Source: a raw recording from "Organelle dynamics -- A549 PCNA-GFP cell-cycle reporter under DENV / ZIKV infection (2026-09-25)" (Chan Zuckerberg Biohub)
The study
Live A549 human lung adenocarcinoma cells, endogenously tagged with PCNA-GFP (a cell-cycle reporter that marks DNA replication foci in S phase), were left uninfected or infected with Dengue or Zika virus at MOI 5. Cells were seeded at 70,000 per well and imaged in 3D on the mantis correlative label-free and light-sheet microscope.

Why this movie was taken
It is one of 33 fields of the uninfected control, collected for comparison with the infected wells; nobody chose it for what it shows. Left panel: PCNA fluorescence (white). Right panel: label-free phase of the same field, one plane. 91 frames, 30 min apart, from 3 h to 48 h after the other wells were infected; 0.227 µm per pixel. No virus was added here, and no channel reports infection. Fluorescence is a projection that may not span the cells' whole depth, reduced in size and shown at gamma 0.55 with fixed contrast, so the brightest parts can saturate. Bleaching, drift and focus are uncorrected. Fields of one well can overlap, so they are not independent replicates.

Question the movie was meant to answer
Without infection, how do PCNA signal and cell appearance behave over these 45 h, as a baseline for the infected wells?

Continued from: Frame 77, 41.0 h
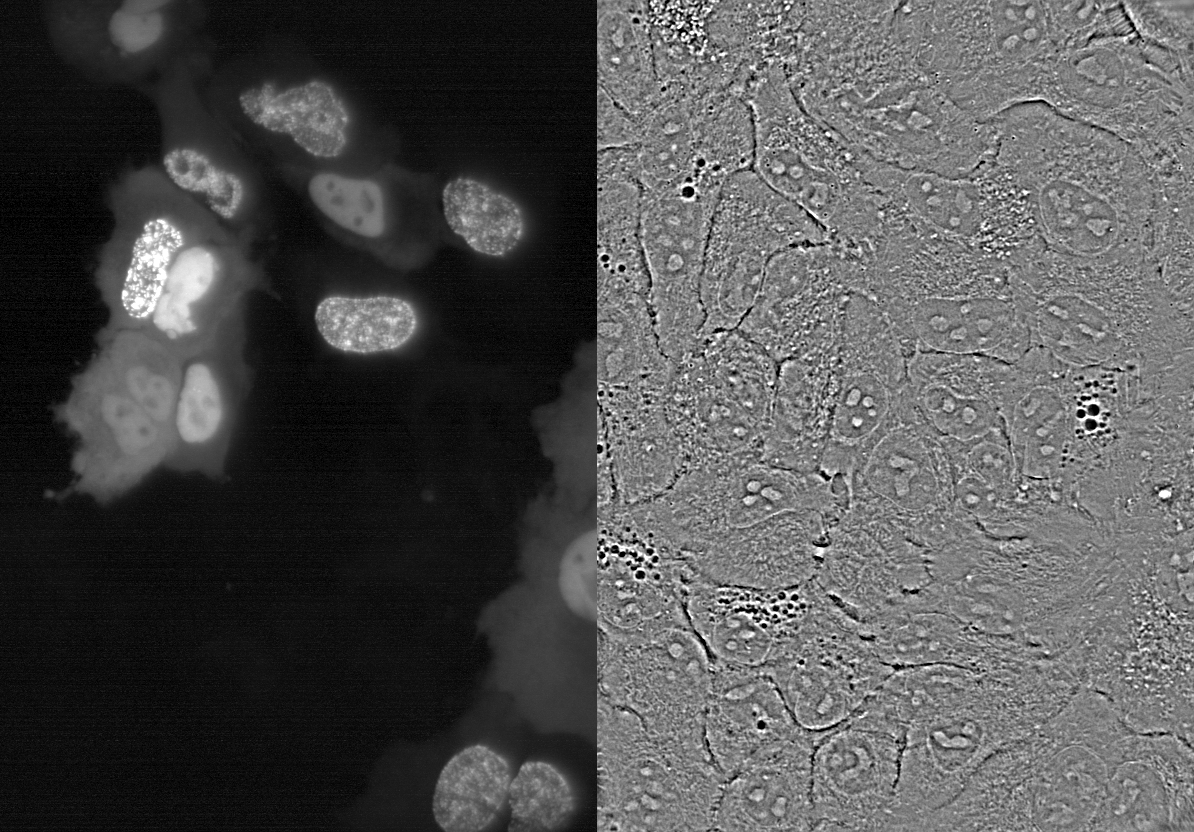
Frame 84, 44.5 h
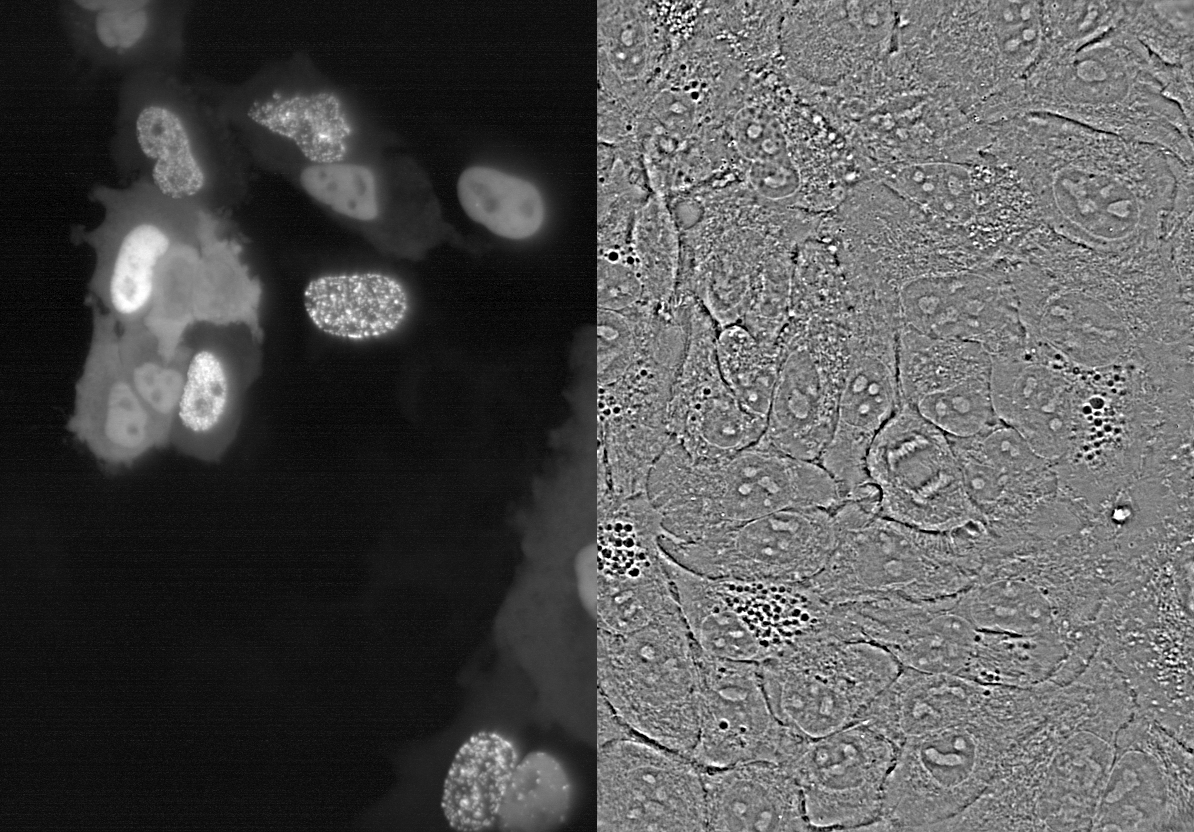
The lobed nucleus enters mitosis on its own, which is strong evidence that the abnormal pair are two overlapping cells. By 43.0 h its cell is a sphere filled with PCNA, crossed by a dark bar that is probably the metaphase plate, while the neighbour's PCNA stays in an intact nucleus. In one cytoplasm, mitotic CDK should normally have broken down both envelopes. Two bodies form by 43.5 h and respread by 44.5 h, with import not yet evident. Despite its rupture history, this cell spent only about 2 h in G2 and divided two ways; segregation accuracy is unknown.

The neighbour's coarse foci become diffuse between 42.0 and 43.0 h, ending an S phase of 14–15 h. The rightmost upper nucleus condenses its foci into a few clusters at 43.5 h and is smooth by 44.0 h, 16 h after they appeared; the smaller bottom nucleus nearly finishes at 44.5 h.

The nucleus below the pair, smooth at 42.0 h, shows its first foci at 42.5 h and is full of them by 43.0 h. It is the lower daughter born at 31.0 h, so its G1 lasted about 11.5 h, some 3 h longer than its sister's. A central low-reporter cell shows two parallel bars, probably anaphase chromatids.

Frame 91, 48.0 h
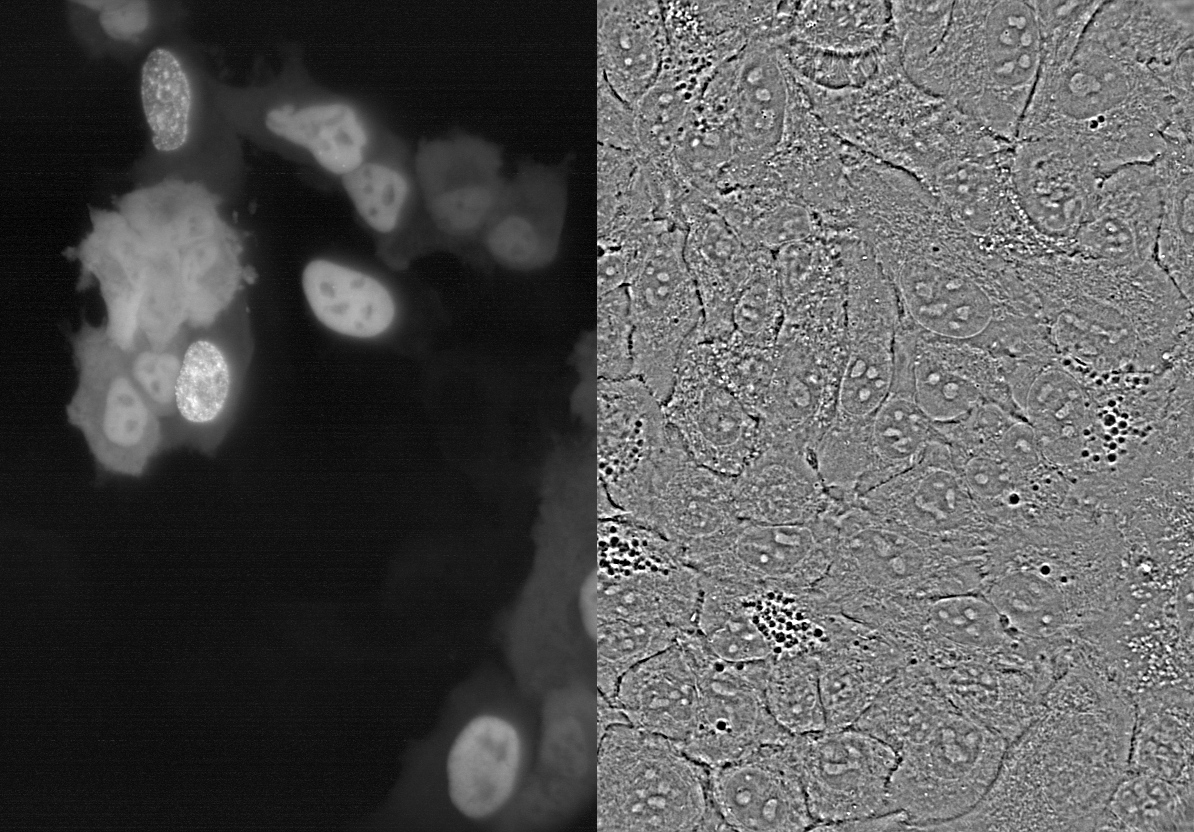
The upper cell of the abnormal pair enters mitosis about 2 h after finishing S phase and 2 h after its lobed sister, as two separate cells would. At 45.0 h it is a sphere filled with PCNA; by 46.0 h it is respreading, probably as two daughters that overlap the sister's. At 48.0 h none of these nuclei clearly stands out, so import has lagged for over 4 h in the lobed cell's daughters, though overlying cytoplasm may mask some. The rightmost upper cell rounds at 46.0 h and is two cells by 46.5 h, again after a G2 of about 2 h; its daughters are already regaining nuclear PCNA. The smaller bottom cell is round at 46.5 h with PCNA throughout and a faint central bar, probably its metaphase plate, about 2 h after S phase.

Three others complete replication. The central nucleus clusters its foci at 46.0 h and has only specks at 47.0 h; the larger bottom one is nearly smooth by 46.0 h. The irregular upper nucleus follows by 48.0 h, after about 19 h, the longest S phase here. The nucleus below the pair and the upper-left one still replicate.

Two kinds of cell stand apart: one daughter born at 23.0 h is still smooth 25 h later, and the round upper nucleus has not divided more than 40 h after its S phase. Several low-reporter cells also round or divide, so this crowded sheet is still cycling, with rounding, blebbing and droplets but no clear death.

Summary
These uninfected A549 cells cycled out of step for all 45 h. Soluble PCNA fills the nucleus in G1 and G2. In S phase, loaded clamps mark replication sites as foci, which begin fine, become fewer and larger, and vanish as replication ends. At mitosis the envelope breaks down and PCNA fills the cell until the daughters' nuclei import it again.

Labelled cells followed through replication mostly took about 12–16 h; one irregular nucleus took about 19 h. Most then entered mitosis about 2 h later, though two took about 5 h. G1 lasted from about 5 to 11.5 h, but one daughter born at 23.0 h was still in G1 at 48.0 h. A pair of touching upper nuclei, possibly one binucleate cell, finished S phase by about 5 and 10.5 h and was never seen to divide. Mitoses were seen from 8.5–10 h through to 47.5 h, including many cells with little reporter.

The cell that divided at 18.0 h gave two overlapping daughters. The lobed one started S phase at 25.0 h and was in mitosis by 43.0 h; the other started at 28.0 h and was round by 45.0 h. The large nucleus stayed smooth until 17.0 h, replicated from 17.5 to 29.5 h and divided at 35–36 h. Cells meanwhile filled the open substrate.

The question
The movie answers it partly. Qualitatively the baseline is clear: foci form and clear in order (4.5–20.5 h, 17.5–29.5 h, 25.0–41.0 h), cells round and divide (17.5–18.5 h, 22.5–23.0 h, 34.5–36.0 h), and no death is clear. Diffuse PCNA, cytoplasmic PCNA, blebbing, rounding, lobed nuclei, long non-dividing cells and droplets all occur without virus, so none alone indicates infection.

Rates are not established. About a dozen lineages carry usable label, many cells show little, and fields of one well are not independent. Display saturation and uncorrected bleaching prevent reading PCNA amount, and crowding changes with time. Any viral effect needs the infected wells.

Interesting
1. The lobed daughter lost its nuclear PCNA barrier at 21.0 and 24.5 h, yet replicated before its sister and divided. A second lobed nucleus lost contrast at 28.0 h, then gained foci and finished a slow S phase. Envelope rupture is likely, and faulty segregation possible. A cell may therefore cycle despite damage. Lamin and cGAS reporters, chromatin imaging and γH2AX staining would test this.

2. Nuclei regained PCNA at very different speeds. Most measured nuclei of daughters born between 18.0 and 36.0 h held about three times the cytoplasmic signal 1.5–3 h after division. The left-edge daughters, born at 38.0 h, reached only about 2.6 times after 10 h, and the abnormal pair's daughters show almost no contrast at 48.0 h. Other cells dividing at 46.5–47.0 h recovered to about 1.7–2.9 times within 1.5 h, so late time or crowding alone does not explain it. The slow cells are bright and overlap, so projection through cytoplasm may add to impaired envelope assembly or import. An NLS reporter and optical sections would separate these.

3. Nine labelled cells spent about 2 h in G2, but the dim edge cell and the large cell spent about 5 h, and the upper pair stayed smooth to the end, over 40 h for the round nucleus. A checkpoint delay or lasting G2 arrest is possible. PCNA falls when several cell types leave the cycle (PMC5464964), yet neither the round upper nucleus nor the stalled G1 daughter dims overall, so quiescence is not shown. With 30 min sampling and few cells, I hold this loosely. Measuring DNA content and p21, with ATR or Wee1 inhibition, would test it.

